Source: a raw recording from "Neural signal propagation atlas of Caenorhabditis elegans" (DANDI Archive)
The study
The authors activate single head neurons of C. elegans with light, one at a time, while imaging calcium across the head, to map how activity passes between neurons and compare this with the anatomical wiring.

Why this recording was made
It is one of many from 113 wild-type-background animals; this clip was not chosen for what it shows. Worm 45, an L4 larva (strain AML462), is immobilized but awake. Neurons carry nuclear GCaMP6s (brighter with more calcium) and the light-activated actuator GUR-3/PRDX-2. Small spots are neuronal nuclei; much larger blobs are probably not neurons. Left: fluorescence. Right: change from the first 8 s, orange up, blue down, saturating at ±100%, each frame averaged with the one before; movement gives paired orange and blue edges. A ring marks the laser's aim, red during a pulse: RMDVR at 7.7-8.2 s, an unidentified neuron at 38.5-39.0 s. A flash only during a pulse can be artefact. Each frame is a maximum projection of about 25 planes, so nuclei at different depths can overlap. 2 volumes/s, 0-59.01 s; no motion or bleaching correction; scale not recorded; the view may be rotated or mirrored.

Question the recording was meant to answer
Does calcium change in the targeted neuron or in others around each pulse, and if so where, when and in which direction?

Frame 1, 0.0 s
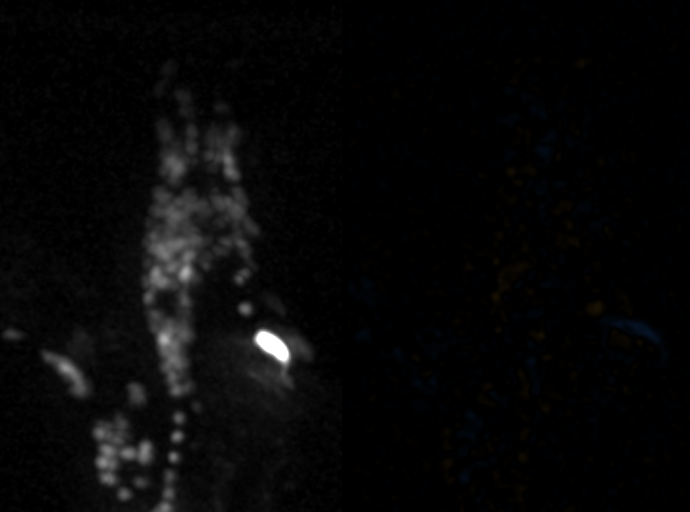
The animal's head nervous system is at rest before any stimulus. Neuronal nuclei pack into ganglia around the pharynx and nerve ring, probably with the nose at the tapering end, while the single-file nuclei beyond the opposite end look like ventral cord motor neurons. A separate cluster beside that chain could be another ganglion of a bent body, but I can't identify it. The intensely bright body and its elongated companions are probably not neurons, perhaps scavenger cells (coelomocytes) carrying a marker.

Worm neurons signal largely by graded voltage, through chemical synapses, gap junctions and neuropeptides. Depolarization opens calcium channels, and nuclear GCaMP6s follows the resulting calcium with some delay. GUR-3/PRDX-2 makes neurons light-sensitive, probably through light-generated peroxide. The first pulse will target RMDVR, a head motor neuron that in other work helps bend the head and connects with other RMD cells, so activity could spread or be suppressed downstream.

Most nuclei now sit close to their pre-stimulus average, with only faint, scattered differences and no coordinated activation. The isolated nucleus near the bright body is slightly above its average, perhaps through spontaneous activity or bleaching. The opposing edges around the bright body suggest slight movement rather than calcium.

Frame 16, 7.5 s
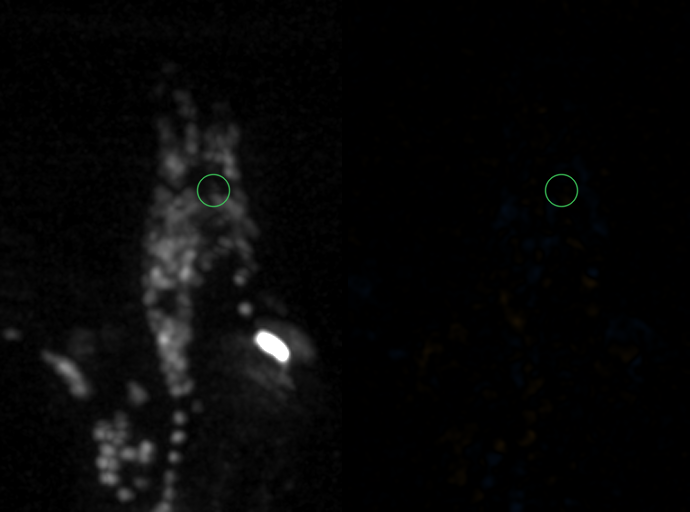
The head network stays at rest up to the edge of the first pulse, with no neuron or group showing a sustained calcium rise or fall over these 7.5 s. The small differences scattered through the ganglia change sign and place from moment to moment, so they look like noise, slight tissue movement or minor spontaneous fluctuation. The slight excess in the isolated nucleus near the bright body has not persisted, which argues against an ongoing calcium rise there.

RMDVR, now marked but not yet lit, lies among dim nuclei at the front edge of the main ganglion mass. The nucleus-poor gap just ahead is probably the nerve ring, where these neurons make most of their synapses. RMDVR shows no clear calcium change before the light. In other work RMD neurons can switch between stable voltage states, but nuclear calcium here shows no sign of such a switch. A clear change that outlasts the pulse would therefore stand out, though overlapping nuclei could blur which cell it belongs to.

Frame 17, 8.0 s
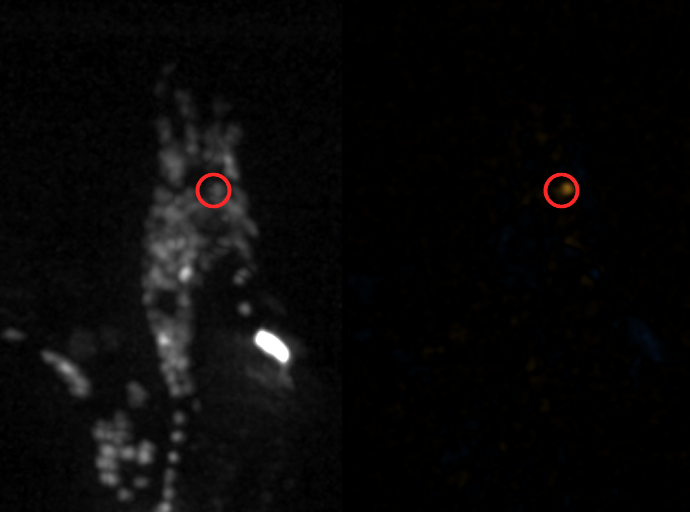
RMDVR's nucleus brightens as the light reaches it, the first clear change at the target. GCaMP6s signal rises in one nucleus-sized spot within the target ring, which showed almost nothing half a second earlier. In this single volume the signal more than doubles, which averaging with the pre-pulse frame understates.

If this is calcium, GUR-3/PRDX-2 has probably depolarized RMDVR and opened its voltage-gated calcium channels, with nuclear calcium following. Only about 0.3 s of light has passed, which is early for a slow nuclear sensor. The stimulating laser could also excite GCaMP6s directly and make the same nucleus-shaped flash, so only a rise that outlasts 8.2 s would establish calcium entry.

One other neuron, in the tapering rear ganglion and far outside the light, also steps up in this volume, by about 40% against earlier fluctuations of about 10%. It could be an unusually fast partner, but one volume can't separate that from chance. The rest of the ganglia stay at the pre-pulse noise level, which doesn't rule out graded voltage signalling to other RMD neurons or partners before nuclear calcium changes.

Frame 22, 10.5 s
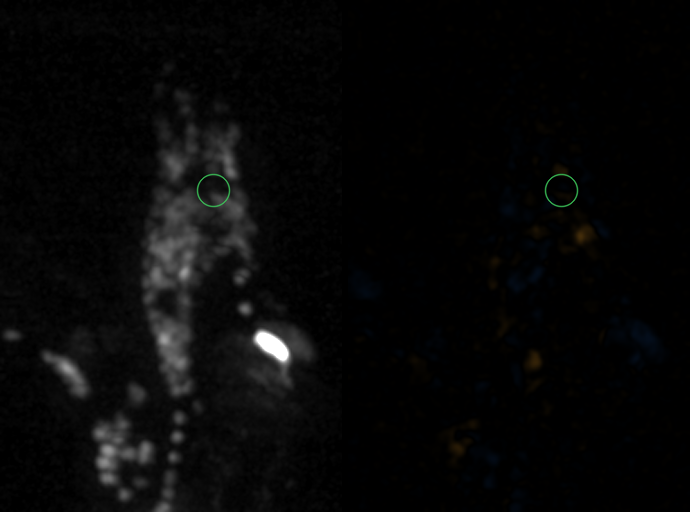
RMDVR's brightening does not outlast its pulse, so it now looks more like a light artefact than calcium entry. The nucleus is back at baseline in the very next volume; the trace left at 8.5 s is averaging with the lit frame. GCaMP6s in a nucleus normally decays over seconds, so this abrupt loss argues against a substantial rise. A small or purely electrical depolarization could still have escaped detection.

Two other neurons are gaining calcium. The one in the tapering rear ganglion, which stepped up in the pulse's own volume, stays raised by about 50-100%. Its sharp onset in an otherwise quiet head fits fast synaptic or gap-junction spread from the illuminated site, though one trial can't exclude a coincident spontaneous event. Another, on the target's flank just behind RMDVR, rises gradually from about 9.5 s, late enough for indirect spread or spontaneous activity.

One nucleus near the bright nucleus of the main ganglion loses about a fifth of its signal from about 8.0-8.5 s. The tissue has barely moved, so lowered calcium is plausible, perhaps through inhibition, although a weak downward drift before the pulse makes the link to the light uncertain. The mixed rises and falls in the separate cluster appear only now and look like movement.

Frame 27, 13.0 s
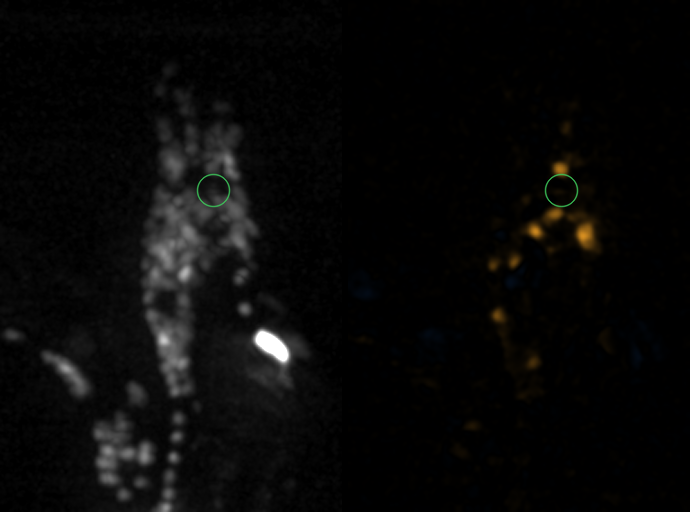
A group of head neurons is now gaining calcium together, the first coordinated activity in this recording. The flank neuron behind RMDVR leads the group and becomes strongest. A second nucleus behind the target climbs from about 11.0 s. From 11.5-12.0 s others join: one just ahead of the target, one immediately behind it, a pair on the opposite flank and one farther back there. Most keep rising to 13.0 s, while the rear-ganglion neuron stays modest. These are nucleus-sized, steadily growing increases, mostly without paired losses, so movement is an unlikely cause.

RMDVR itself is at most faintly raised from 12.0 s, after its neighbours, so it isn't visibly driving this. Shared ramps over seconds resemble the coordinated motor-command states of immobilized worms in other work, probably held together by gap junctions and recurrent synapses. The pulse may have triggered it through undetected depolarization, which the rear-ganglion neuron's step during the light makes more plausible, but a spontaneous state change fits too. The nucleus near the bright nucleus stays about a fifth below its early level as the group rises, consistent with an opposing neuron, though inhibition remains unproven.

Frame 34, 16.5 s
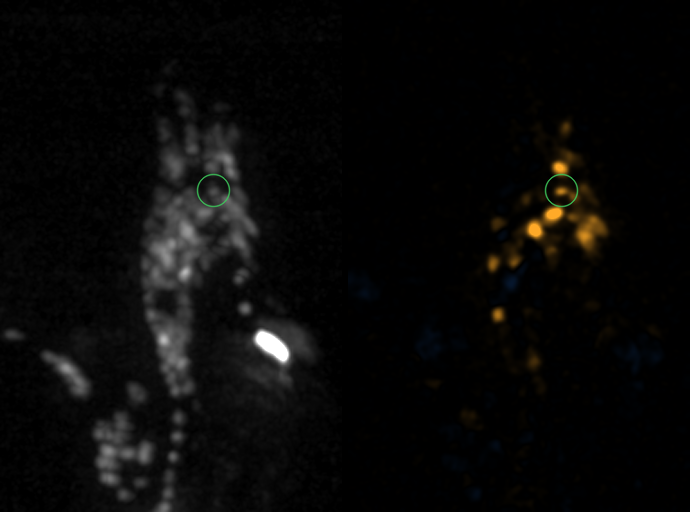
The shared activity deepens, and RMDVR now joins late as a follower. The nucleus within the target ring is only faintly up at 14.0 s, clear by 15.0 s and sustained through 16.5 s. This begins about 6 s after the light ended and after its neighbours rose, so it isn't a light flash and fits calcium entry. If this is the targeted nucleus, its sensor works, making a large missed calcium response to the pulse less likely. Synapses or gap junctions from already active partners probably recruit it, although a delayed effect of the light can't be excluded. A nucleus at its outer rear edge starts a slower rise at about the same time.

The two neurons behind RMDVR become the strongest, the nearer one climbing sharply after 15.0 s, while the one ahead also strengthens. The flank neuron that led softens from about 16.0 s as signal spreads to its outer side, suggesting decay with a neighbour joining, or slight movement. The opposite-flank neurons remain raised. The loss near the bright nucleus persists and looks deeper by 16.5 s, hinting at lower calcium in an opposing neuron.

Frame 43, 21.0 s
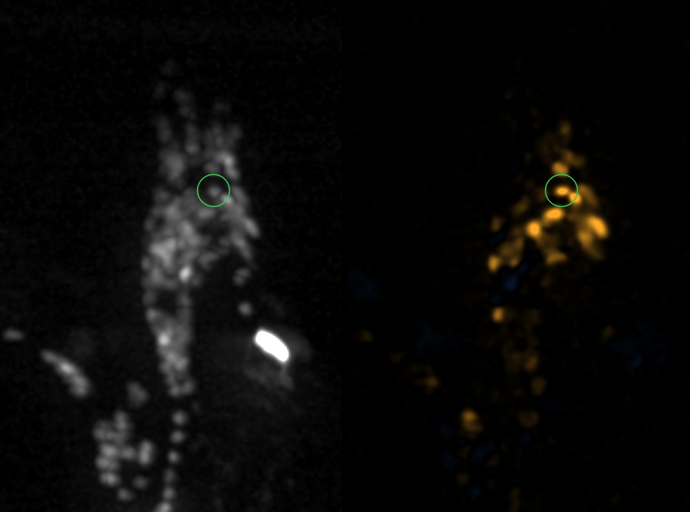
The coordinated state is now spreading to new neurons while some earlier members pass their peak. RMDVR keeps gaining calcium to about 18-19 s and then holds, more than 10 s after its pulse, which fits sustained depolarization. The nucleus at its outer rear edge, which began rising with it at about 15 s, keeps climbing more slowly and is strong by 21.0 s. On that flank, activity shifts to the outer neuron, now among the brightest, supporting recruitment of a neighbour as the first leader fades. The neuron ahead of RMDVR weakens after about 19 s, and the two behind soften slightly by 21.0 s.

These staggered rises and falls suggest activity passing through linked neurons, probably by synapses and gap junctions, though differing calcium kinetics could contribute. Weaker signal also appears in one nucleus of the separate cluster from about 17 s, and across the rear ganglion and in the first cord-like nucleus from about 19 s. This could be wider motor recruitment, but such faint changes could also reflect slight movement. The loss near the bright nucleus deepens to about 30% as the group strengthens, with almost no tissue displacement, which favours falling calcium in an opposing neuron, though inhibition isn't shown directly.

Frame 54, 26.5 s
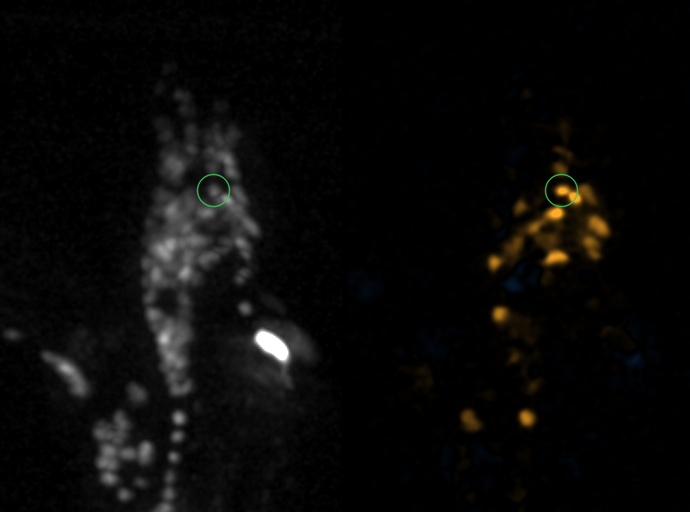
The coordinated state persists, but its membership keeps shifting toward the rear. RMDVR, its outer rear neighbour and the nearer neuron behind it hold their raised calcium, so RMDVR has been up for over 11 s, more like sustained depolarization than a brief transient. The farther neuron behind it declines steadily, as does the one ahead. A nucleus at the rear edge of the active group instead climbs to about 24 s and stays among the strongest. The outer flank neuron holds to 25.5 s, then softens, perhaps partly through slight movement.

The first cord-like nucleus strengthens to a clear, unpaired, nucleus-shaped signal, and the rear-ganglion and separate-cluster nuclei stay up. This favours real calcium entry over the movement I allowed for earlier, and suggests that the head state reaches motor neurons, probably through descending command synapses or gap junctions. The weaker signal elsewhere in the rear ganglion remains uncertain. The small loss near the bright nucleus persists, consistent with an opposing neuron but still unproven.

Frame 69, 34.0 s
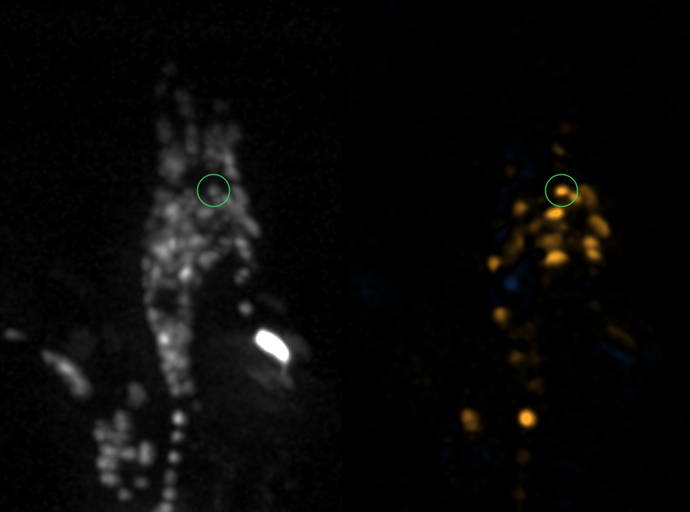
The coordinated state is being maintained rather than spreading further through the head, while activity strengthens in the cord. RMDVR stays raised, softening only slightly by 34.0 s, almost 20 s after it clearly joined, which favours sustained depolarization through persistent input or its own bistability. Its outer rear neighbour fades steadily after about 28 s and the neuron ahead nearly returns to baseline, so RMDVR does not hold all its neighbours active. The nearer neuron behind softens late, the rear-edge neuron stays strong, and a pair behind the outer flank neuron sharpens from about 29 s.

The first cord-like nucleus climbs to become one of the brightest, and two farther along the chain show faint signal with a quieter one between. This may reflect alternating motor neuron classes recruited by descending command neurons, but these traces remain near noise.

The loss near the bright nucleus is compact, nucleus-sized and has deepened to about 40%, while the tissue around it has barely shifted. This strengthens the case for an opposing neuron whose calcium falls while the group is active; bleaching would not be expected to spare its neighbours. The next pulse will therefore reach an active network, not a resting one.

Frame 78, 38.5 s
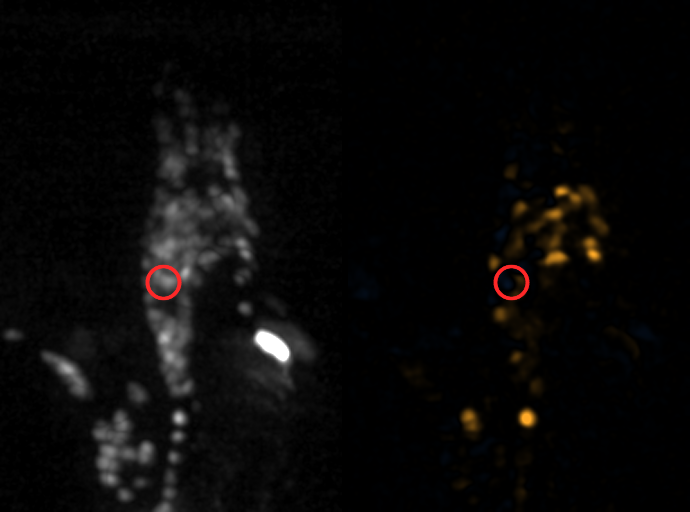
The second target flashes as its pulse begins, briefly cancelling the signal loss that had persisted there while the head group was active. This is the site I described as a possible opposing neuron. It stays compact and about 40-45% below its early level from 35.5 to 38.0 s, with too little tissue movement to explain it, strengthening the case for lowered calcium. In the lit volume the site jumps to slightly above its early level, and its inner side more than doubles; averaging with the dark volume leaves only a smaller loss and a faint inner-edge gain. GUR-3/PRDX-2 may be depolarizing the neuron and letting calcium in, but RMDVR's brief flash makes direct excitation of GCaMP6s at least as likely. Only a rise outlasting 39.0 s would favour calcium entry.

The surrounding state is slowly weakening rather than ending. RMDVR and the nearer neuron behind it soften but stay raised, as does the rear-edge neuron, while the first cord-like nucleus stays strong. Because this softening began before the light, it can't be attributed to the pulse, and no other neuron yet shows a distinct response.

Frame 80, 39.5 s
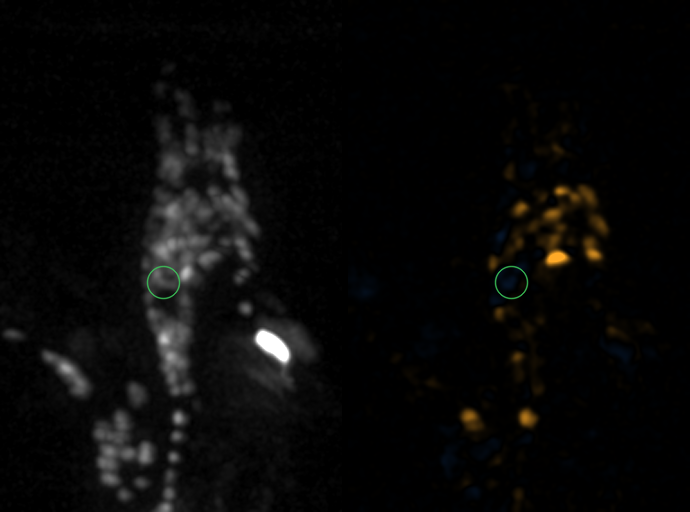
The second target's brightening ends with its pulse, so this neuron, like RMDVR, shows no sustained calcium rise at once. The flash is already weaker in the 39.0 s volume, as the light ends, and by 39.5 s it is gone and the compact loss has returned, about a third below the early level. GCaMP6s would normally hold a real calcium rise for longer, which favours direct excitation by the laser. A small depolarization could still have gone undetected.

No other neuron shows a clear response within a second of the pulse. The already active rear-edge neuron looks brightest in the head at 39.5 s, but its signal peaks at 39.0 s and is already falling, and swings nearly this large occurred before the light. Fluctuation in the ongoing state is therefore likelier than fast drive from the target.

The first cord-like nucleus dims over the same second, but it too had been swinging as widely before the pulse, and paired edges near the bright body suggest slight movement contributes. RMDVR and most of the active group change little.

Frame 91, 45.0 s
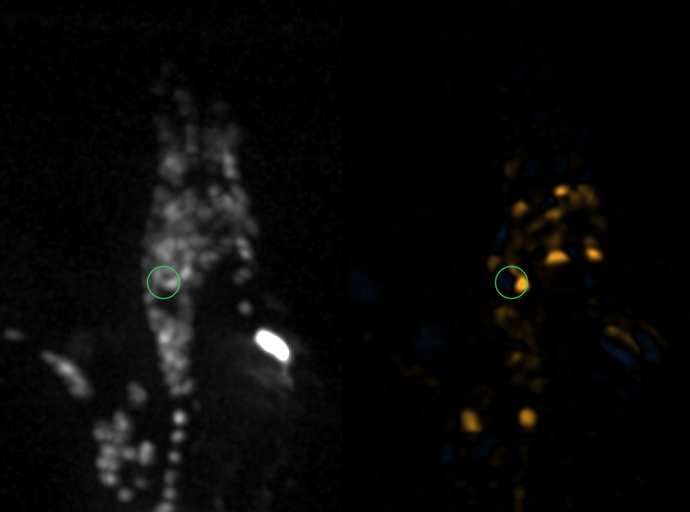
A neuron at the second target's inner edge is now gaining calcium, starting about 2 s after the light ended. Its signal lifts from 41.0-41.5 s, stays weak to 43.0 s, then climbs steeply to be among the strongest in the head by 45.0 s. A steady rise this late can't be a laser flash, and it far exceeds the adjoining loss, so movement alone is unlikely. The gain overlaps the place where the pulse brightening was strongest, so it could be a delayed response of an illuminated neuron. In another animal of this dataset, the targeted AIMR also flashed only in the light and then rose about 3 s after it. An overlapping neighbour recruited through synapses or gap junctions, or by the ongoing state, is equally plausible. The loss beside it shrinks in step with the rise to only a weak deficit by 45.0 s, so either inhibition there is lifting or the bright neighbour is spilling over it.

The rear-edge neuron keeps fluctuating while staying high, and the first cord-like nucleus rebounds at 40.0-40.5 s, so its dimming was probably fluctuation or movement. RMDVR and much of the head group stay raised.

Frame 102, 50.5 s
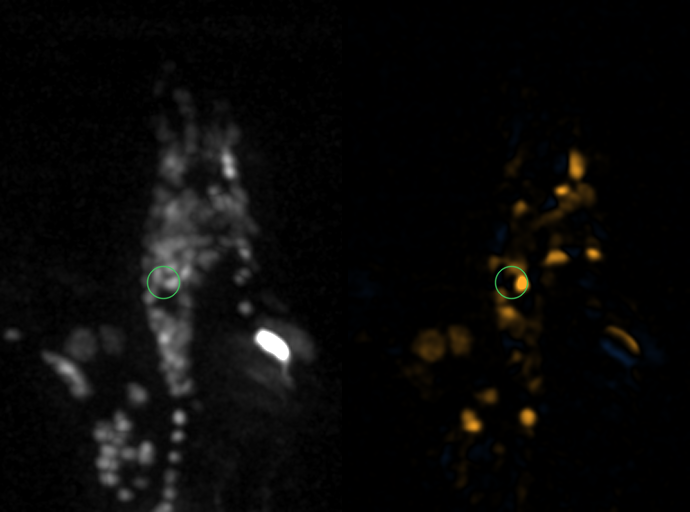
The inner-edge neuron at the second target now holds high calcium. Its signal strengthens after 45.0 s and stays near its maximum through 50.5 s, so it looks more like sustained depolarization than a brief transient. The adjoining loss has returned to its early level, perhaps as inhibition lifts, though spill-over from the bright neighbour could mask it.

The active network also gains members. An elongated signal ahead of the probable nerve ring, perhaps two overlapping nuclei, lifts from about 46 s, is clear by 48.0 s and strong by 50.5 s. A neuron at the second target's front inner edge and another just behind the target also climb, the latter clear from about 48.5 s. These become clear 7-10 s after the light, so later recruitment or spontaneous activity is likelier than direct drive from the target. Most earlier members stay raised, including the first cord-like nucleus.

Two large round bodies beside the rear ganglion brighten nearly together between 49.5 and 50.5 s, the smaller slightly ahead. They are probably non-neuronal, perhaps intestinal nuclei moving into the imaged depth; a calcium rise there is possible but unproven.

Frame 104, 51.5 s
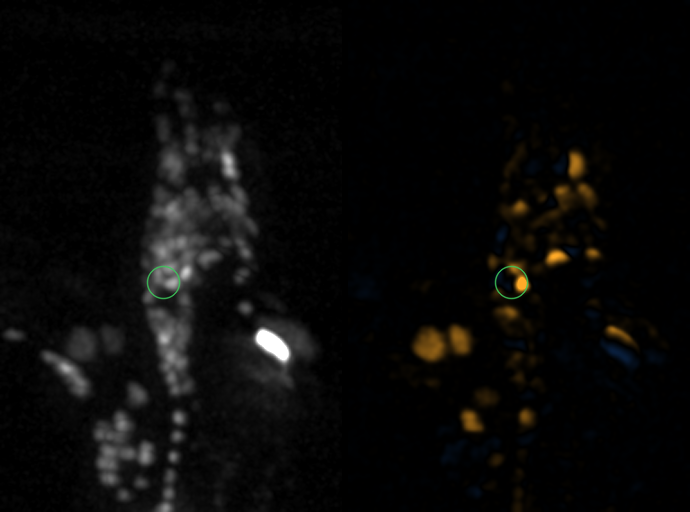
The two large round bodies beside the rear ganglion reach their peak by 51.0 s; the larger holds its level at 51.5 s while the smaller, which led, already begins to fall. Each brightens across its whole area with no paired loss, and the elongated body nearby barely changes. That makes a sideways shift unlikely and strengthens the case for calcium entry. If these are anterior intestinal nuclei, a calcium wave could reach both through gap junctions; in other work such waves travel along the gut and help pace defecation (PMC4657007). Their identity is uncertain, though, and a local change in depth could still contribute. Nothing links them to either pulse.

The inner-edge neuron at the second target keeps its high calcium, now about 10 s after its rise began, and the neuron ahead of the probable nerve ring also stays active. The rear-edge neuron fluctuates but stays high while the flank neuron beside it weakens. The first cord-like nucleus and those in the separate cluster soften too, perhaps through weaker descending drive, but earlier dips there proved temporary.

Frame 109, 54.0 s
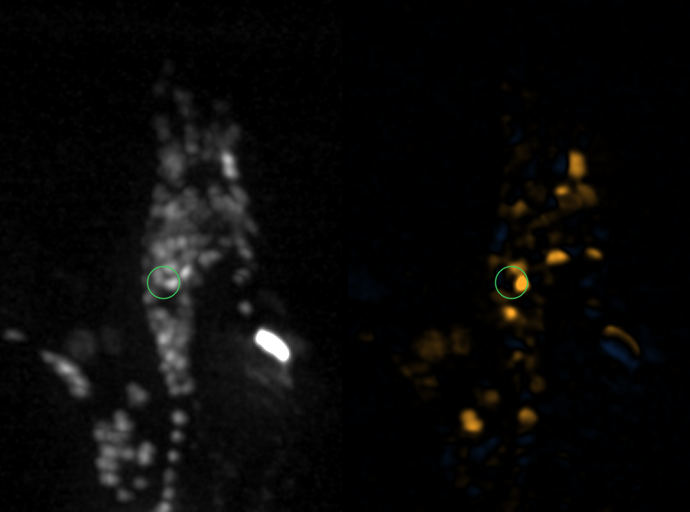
The two large round bodies beside the rear ganglion are now losing the calcium signal they gained together. Both fade gradually from about 52.0 s, the smaller one slightly ahead, and only a weak excess remains by 54.0 s. A rise within about 1.5 s followed by a slower fall over 2-3 s, with no sideways displacement, fits a shared calcium transient as pumps clear the ion. If these are intestinal nuclei, gap junctions could explain the near synchrony, but a gradual depth change isn't excluded.

The neuron just behind the second target strengthens further: its diffuse signal, climbing since about 48 s, is compact and strong by 54.0 s. The neuron at the target's front inner edge also keeps climbing. Both became clear many seconds after the pulse and rise slowly, so they were more likely recruited by active partners, or spontaneously, than by the light. The target's inner-edge neuron stays high. The first cord-like nucleus and the separate-cluster nucleus persist, the latter strengthening again by 54.0 s, so their recent softening doesn't show lasting loss of descending drive.

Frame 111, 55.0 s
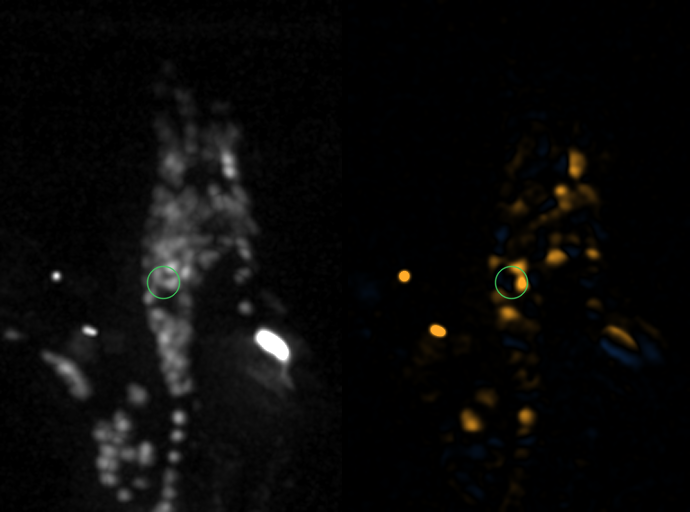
The calcium transient in the two large round bodies is nearly over. Their shared signal fades through 54.5 s to a trace at 55.0 s, completing a rise and fall of about 5 s that fits calcium entering and then being cleared, although their identity and a depth change remain unresolved.

Two intensely bright, sharp-edged spots appear abruptly at 55.0 s, one over the larger round body and one well outside the neuronal ganglia. No nuclei were visible at either place, and nuclear GCaMP6s would be unlikely to jump this far in half a second, so they are probably passing fluorescent particles or a detector event, not neurons firing.

The active head network persists but some members soften, including the second target's inner-edge neuron, now clearly below its peak of about 50 s, the rear-edge neuron and the flank neuron beside it. The neuron just behind the target weakens for a single volume and recovers by 55.0 s, which looks like fluctuation or slight movement rather than lost recruitment. The first cord-like and separate-cluster nuclei stay raised.

